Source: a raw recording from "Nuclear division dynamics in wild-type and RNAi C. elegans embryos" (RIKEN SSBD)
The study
A collection of 3D time-lapse recordings of early C. elegans embryos, either wild type (N2) or with one gene silenced by RNAi, made to measure nuclear division dynamics.

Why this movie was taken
It is one recording of many, not chosen for what it shows, and may be uneventful. It films one embryo after RNAi of Y49E10.14. The caption calls this gene ani-1, but that sequence name is normally assigned to pie-1, so the target's common name is uncertain. Imaging is label-free DIC: there is no fluorescent marker, and grey levels reflect optical relief, not the amount of a molecule. The six panels, in reading order, are six focal planes of the same embryo 3.5 µm apart, so a nucleus can pass from one panel to the next. Scale 0.158 µm per pixel. There are 180 frames, 40 s apart, from 0 to 119.3 min; time since fertilisation is not recorded and anterior is not marked. Each frame was shrunk and divided by its median brightness, so overall brightness changes over time are not meaningful. 28 frames are missing and appear black. Material between planes is not sampled.

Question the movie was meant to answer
When and where do nuclei divide in this RNAi-treated embryo, and how does this compare with wild type?

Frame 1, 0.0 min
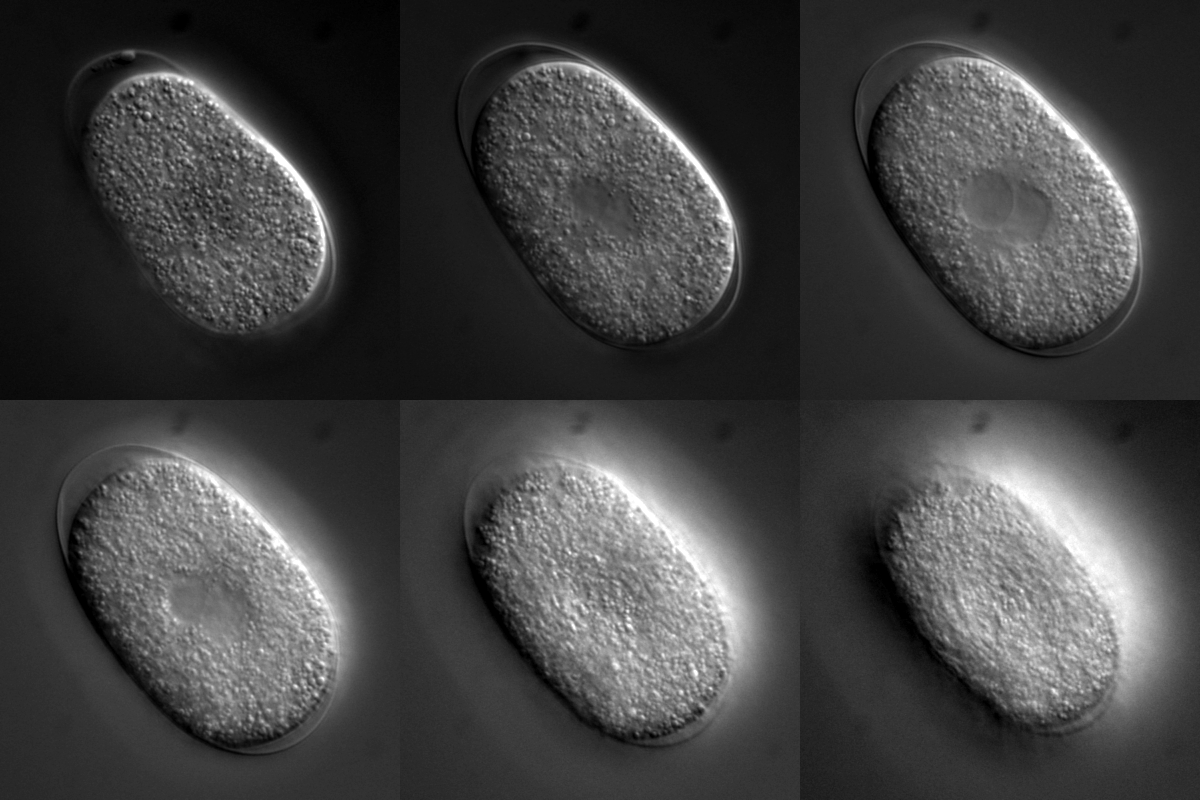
This is a one-cell C. elegans embryo inside its eggshell: a yolk-granule-filled zygote carrying a maternal and a paternal pronucleus. Normally the two pronuclei meet, and microtubules from the sperm-derived centrosomes centre the pair and turn it so that the spindle forms along the long axis. PAR polarity then displaces the spindle posteriorly, giving a larger AB and a smaller P1, which divide at different times.

The zygote is now in late prophase or just before it, after pronuclear meeting and before nuclear envelope breakdown. Two smooth, granule-free pronuclei press together in the third plane, with a sharp boundary between them, and parts of the pair reach the adjacent planes. Centration looks nearly complete, since the pair sits close to mid-embryo. Their contact face still lies oblique to the long axis, so rotation is probably unfinished, although the centrosomes cannot be resolved. A small body under the shell at one end may be a polar body, which would suggest that end is anterior.

The test is when and where nuclei divide after knockdown. PIE-1 loss is known mainly to alter germline fate, whereas ANI-1 (anillin) loss affects cortical contractility. The smooth cortex here does not distinguish them, because pseudocleavage would normally be relaxing by now.

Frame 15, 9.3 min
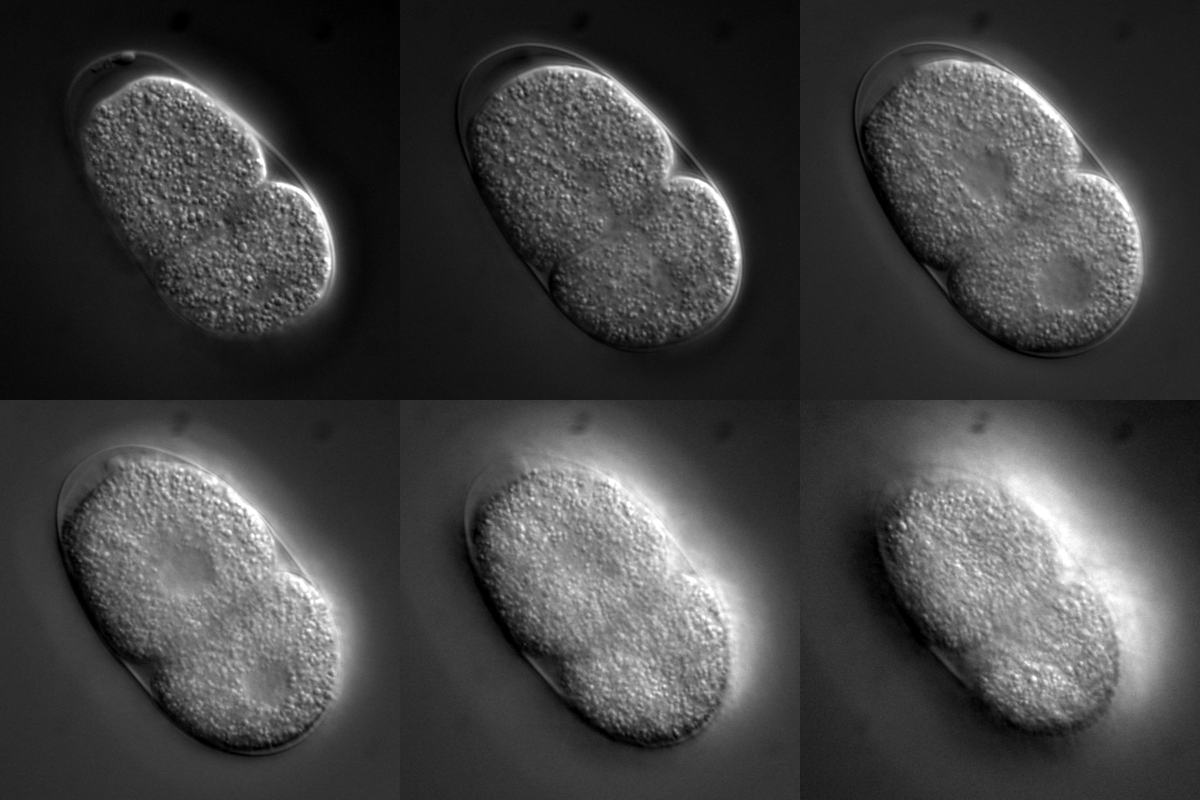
The zygote has gone through its first mitosis and cleaved into AB and P1. The pronuclear outlines fade by 1.3 min, when a faint contact line remains, and are gone by 2.0 min, so the envelopes have probably broken down and the chromosomes can attach to spindle microtubules. By 4.0 min the actomyosin ring is drawing in a furrow across the long axis. The spindle must therefore have aligned with that axis, finishing the rotation that looked incomplete. The furrow lies off-centre, leaving a larger cell beside the putative polar body, presumably AB, and a smaller P1, so PAR-dependent spindle displacement appears intact.

The furrow indents both flanks at 4.0-4.7 min and looks somewhat deeper on one of them. In other work the zygote's ring closes unilaterally and becomes symmetric when ANI-1 is depleted (PMC12013513). The ring is not seen end-on here and DIC shades the two flanks differently, so this modest asymmetry does not settle whether ANI-1 is working.

Granule-free nuclei become recognisable by about 8 min. At 9.3 min both daughters are in interphase, their nuclei spanning the third and fourth planes, which fits reassembled envelopes and DNA replication beginning. No nuclear division defect is evident.

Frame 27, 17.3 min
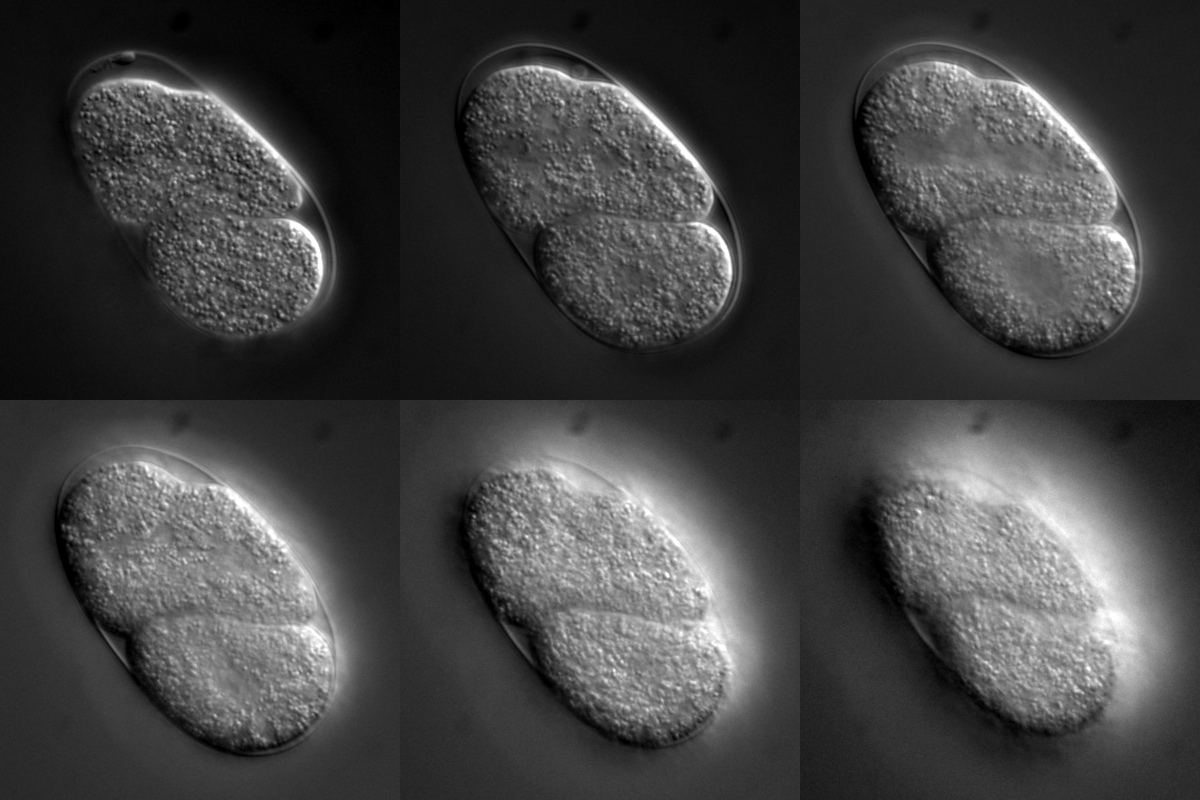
AB is dividing ahead of P1, so the normal two-cell asynchrony survives this knockdown. Both interphase nuclei become larger and clearer by 12-13 min, fitting nuclear growth during DNA replication and preparation for mitosis. AB's nucleus still has an outline at 14.7 min. By 17.3 min it has been replaced by a granule-free band along a stretched cell, with a furrow starting at the anterior surface. AB is therefore probably in late anaphase; envelope breakdown and metaphase fell between these two times.

Elongating AB tilts against the eggshell, sliding one future daughter along P1 and turning the AB-P1 boundary. This is how the ABa and ABp positions normally arise, with the spindle skewing as the shell confines it.

P1 shows no furrow. Its nucleus is still outlined at 15.3 min but has become a diffuse, rounded clear zone by 16.7-17.3 min, suggesting that its envelope has already broken down and that it is near metaphase, a short way behind AB. In wild type, P1 lags because PAR polarity gives AB more mitotic activators and makes P1's replication checkpoint act more strongly. Neither candidate target is distinguished by this timing.

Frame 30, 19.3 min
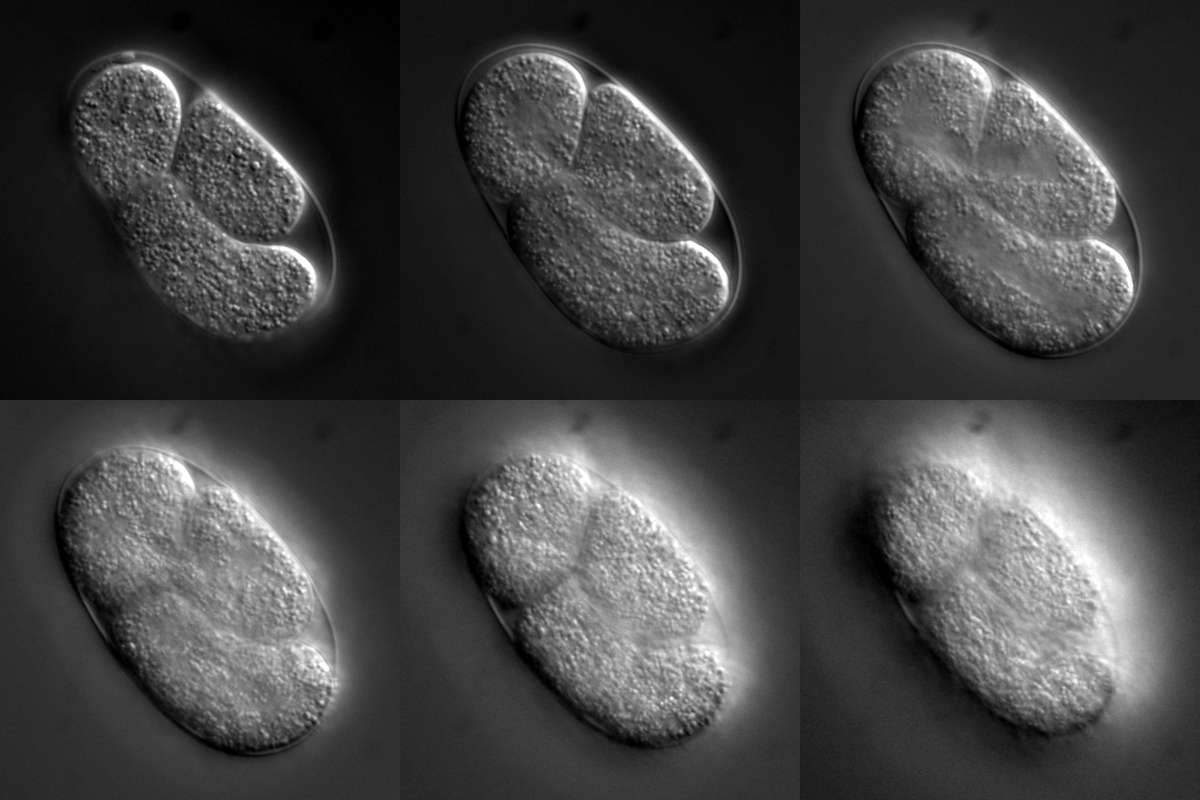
AB is finishing cytokinesis while P1 goes through anaphase, so P1 trails by roughly two minutes, similar to the wild-type lag. The AB furrow deepens fast, mostly by 18.7 min. It now reaches P1 in the shallowest and deepest planes but only about halfway in the third, where the last cytoplasmic bridge lies toward P1. The contractile ring is therefore closing off-centre, toward P1. In other work this one-sided closure of the AB ring needs contact with P1 and weakens when anillin is depleted (PMC10709429), so it weakly favours functional ANI-1, although partial knockdown would be missed and ANI-1 is largely dispensable for cytokinesis itself at this stage.

P1's rounded clear zone stretches from 18.0 min into a long band as the cell elongates, fitting spindle elongation and chromosome separation. Its spindle lies along the embryo's long axis, as expected after P1's centrosome rotation. P1 now bends around presumptive ABp, and its anterior end reaches toward ABa, foreshadowing ventral EMS and posterior P2. No definite P1 furrow is visible.

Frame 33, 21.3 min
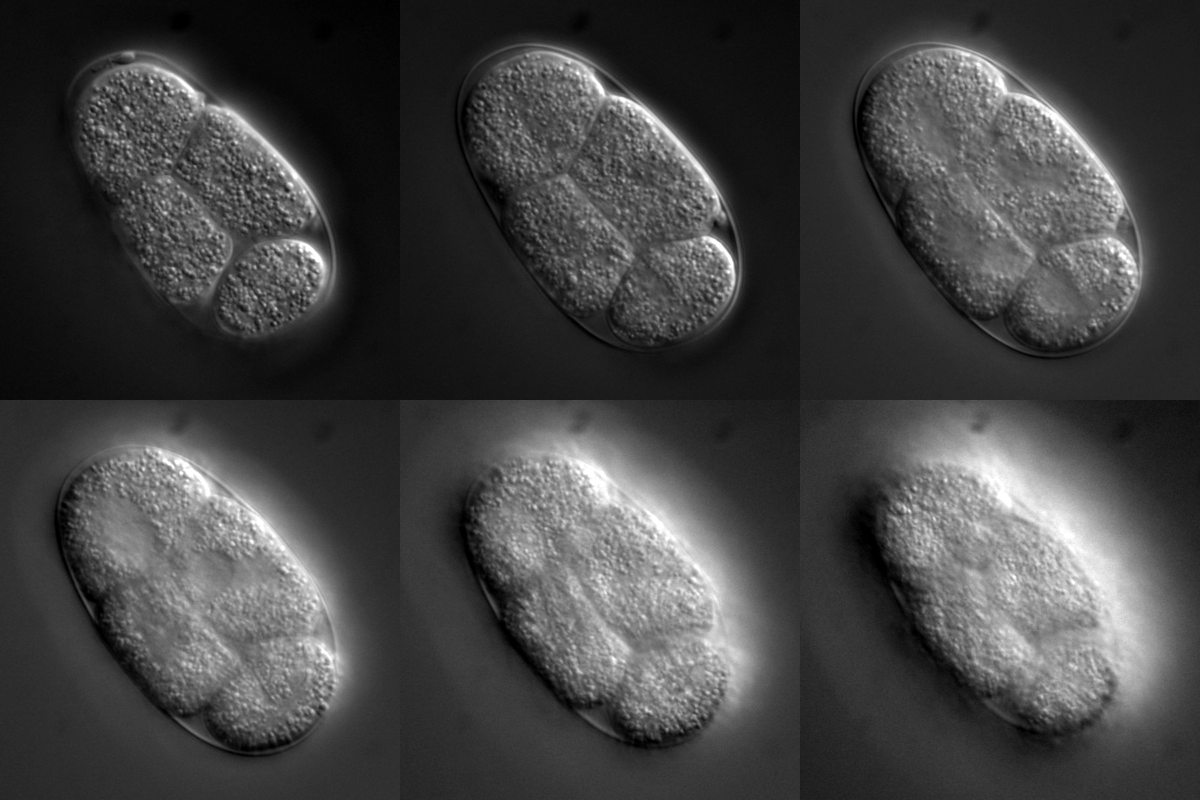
P1 has cleaved into presumptive EMS and the smaller posterior P2, making a four-cell embryo. P1's furrow must have appeared and cut most of the way across within 80 s, because none was definite at 19.3 min and a boundary separates the daughters by 20.7 min. The inequality fits a posteriorly displaced P1 spindle, so a second PAR-dependent asymmetric division appears intact.

ABa and ABp are settling together. Their deep cleft has narrowed to a shallow notch above a flattened contact, probably as cortical tension relaxes and adhesion spreads the contact. The result is the normal rhombus: ABp and EMS meet along a long face, separating ABa from P2. In wild type, P2 signals to ABp through Notch and to EMS through Wnt/Src across such contacts.

Granule-free patches lie in all four cells, including beside P2's border with EMS, but sharp nuclear outlines are not yet resolved, fitting telophase or early nuclear reformation. No division defect is evident; PIE-1 loss would not be expected to show yet.

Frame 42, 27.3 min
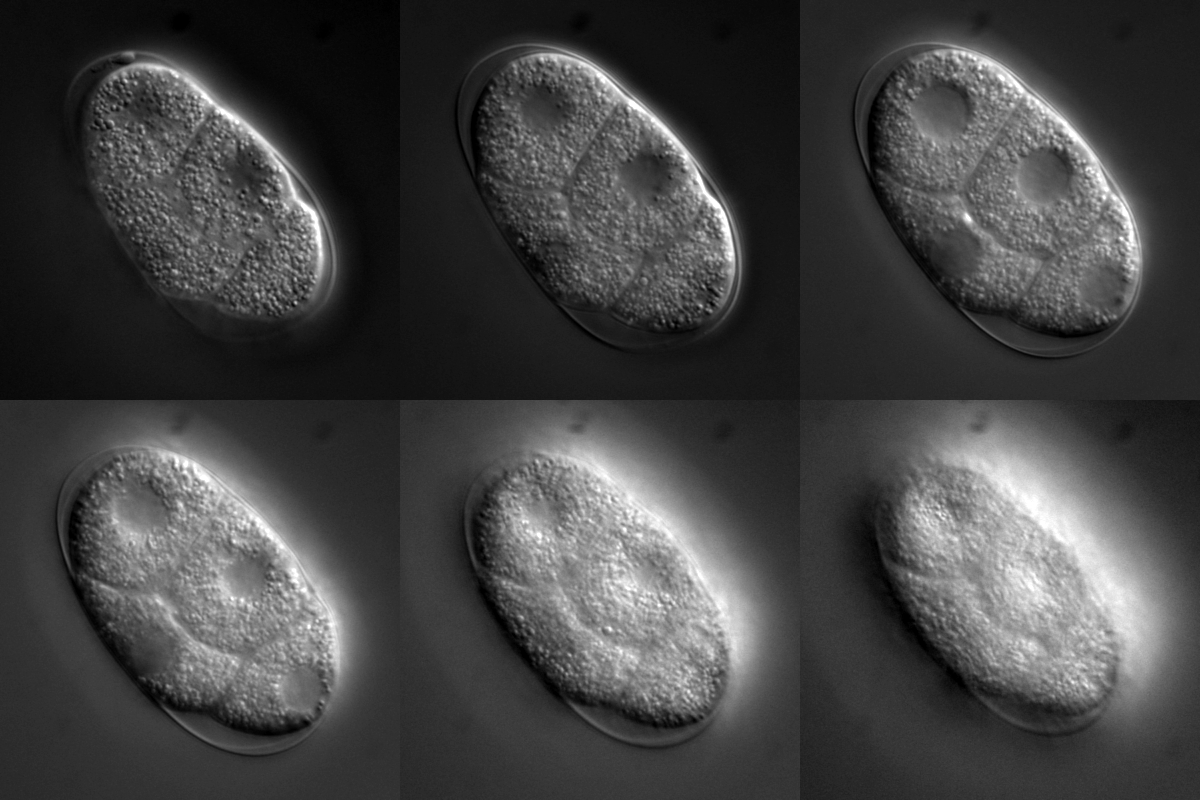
The four cells have entered interphase, and their nuclei have re-formed and grown, which fits envelope reassembly, import of nuclear proteins and DNA replication. The AB daughters keep their lead: ABa and ABp have round nuclei by about 22.7-23.3 min, EMS becomes clear by 24.0 min, and P2, still with an irregular elongated clear zone then, has a distinct and smaller round nucleus by 27.3 min. All four envelopes appear intact, so no cell is yet visibly in mitosis. The large AB nuclei suggest that this pair will divide first.

The cells have also packed together, probably as cortical tension falls and cadherin-based adhesion expands their contacts. P2, rounded and deeply notched until 24.0 min, now flattens against ABp and EMS, while EMS curves around ABp and fluid space opens beneath the shell. The EMS nucleus has shifted toward its outer surface, and P2's toward the posterior; reshaping or centrosome-driven movement could explain this. No nuclear defect distinguishes the candidate targets.

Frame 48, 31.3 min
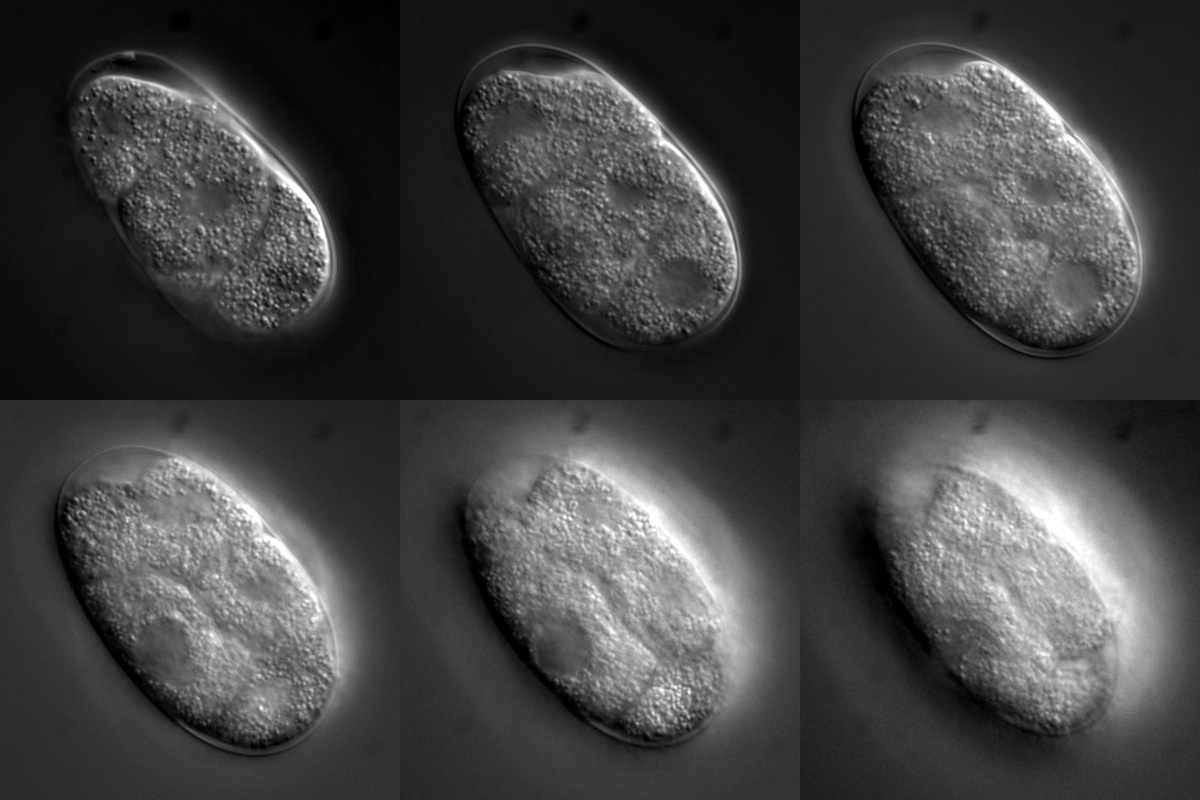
ABa and ABp are going through mitosis while EMS and P2 remain in interphase or prophase, supporting the earlier prediction that the AB pair would lead. The AB nuclei are sharply outlined at 28.0 min, blur between about 28.7 and 30.0 min, and by 31.3 min are elongated, diffuse clear zones spanning several planes. Envelope breakdown near 29 min followed by anaphase fits best, although the spindles and chromosomes themselves are not seen. EMS and P2 still have large, sharply bounded nuclei, so the somatic-germline cycle offset persists. No definite AB furrow is visible.

The whole embryo also turns inside its shell, mostly after 30.0 min. The EMS nucleus moves from the third and fourth planes to the fourth and fifth, while P2's moves shallower; fluid space closes near P2 and opens around ABa. In wild type, AB spindles lie roughly left-right, and their elongation under the confining shell can roll a mounted embryo. Chiral cortical flows also arise in dividing AB-lineage cells and drive their skew (PMC7394549). Either could be the cause here, although spindle axes are unresolved. Focal-plane changes therefore do not imply nuclear migration within cells.

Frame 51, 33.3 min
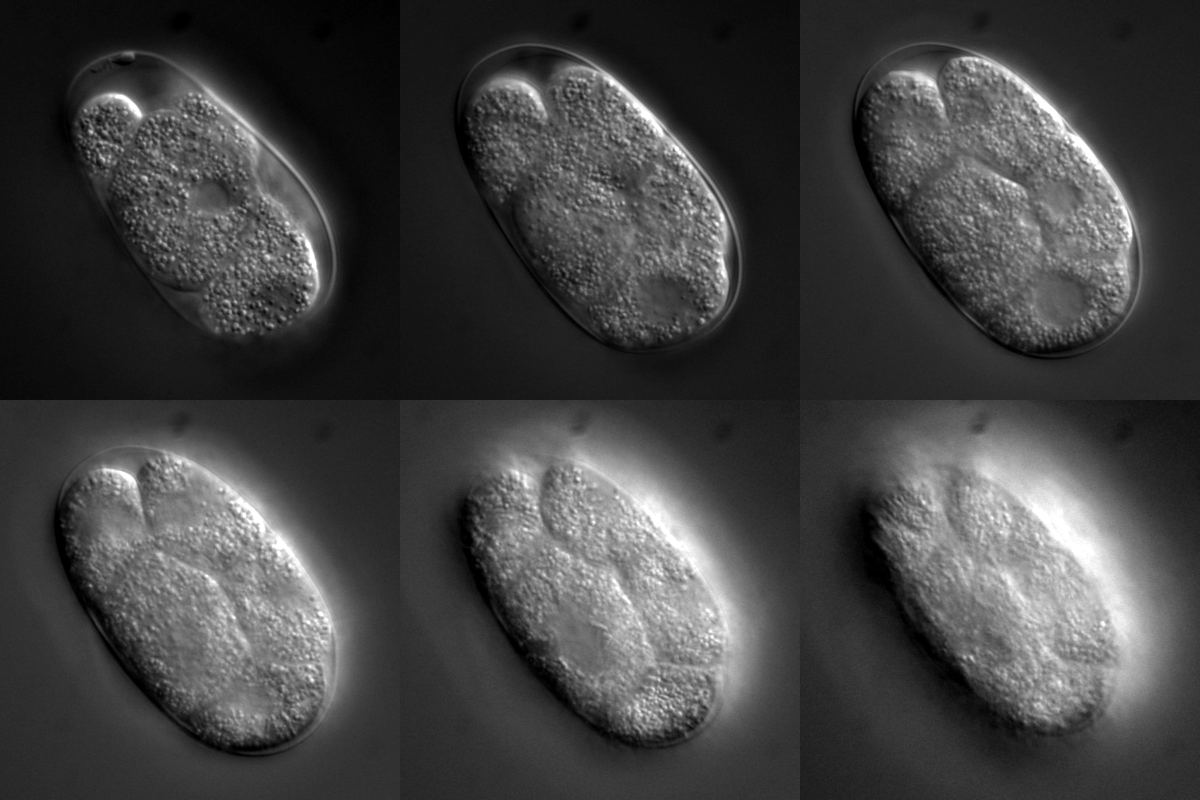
ABa and ABp have gone through anaphase and are finishing division while EMS enters mitosis, so the wild-type-like order, AB pair, then EMS, then P2, continues. ABa's furrow opens at its anterior surface by 32.0 min and separates two rounded lobes through most planes by 33.3 min. A clear, round nucleus sharpens in the shallowest plane, and another lies laterally offset in the third. They are probably ABp's re-forming daughter nuclei, although its furrow is harder to trace. This offset in depth fits an oblique, roughly left-right spindle; in wild type such skewing helps establish left-right asymmetry.

EMS loses its sharp nuclear outline after 32.0 min, leaving a diffuse clear zone and suggesting envelope breakdown. P2's nucleus remains bounded, consistent with its slower germline cycle. No division defect is evident.

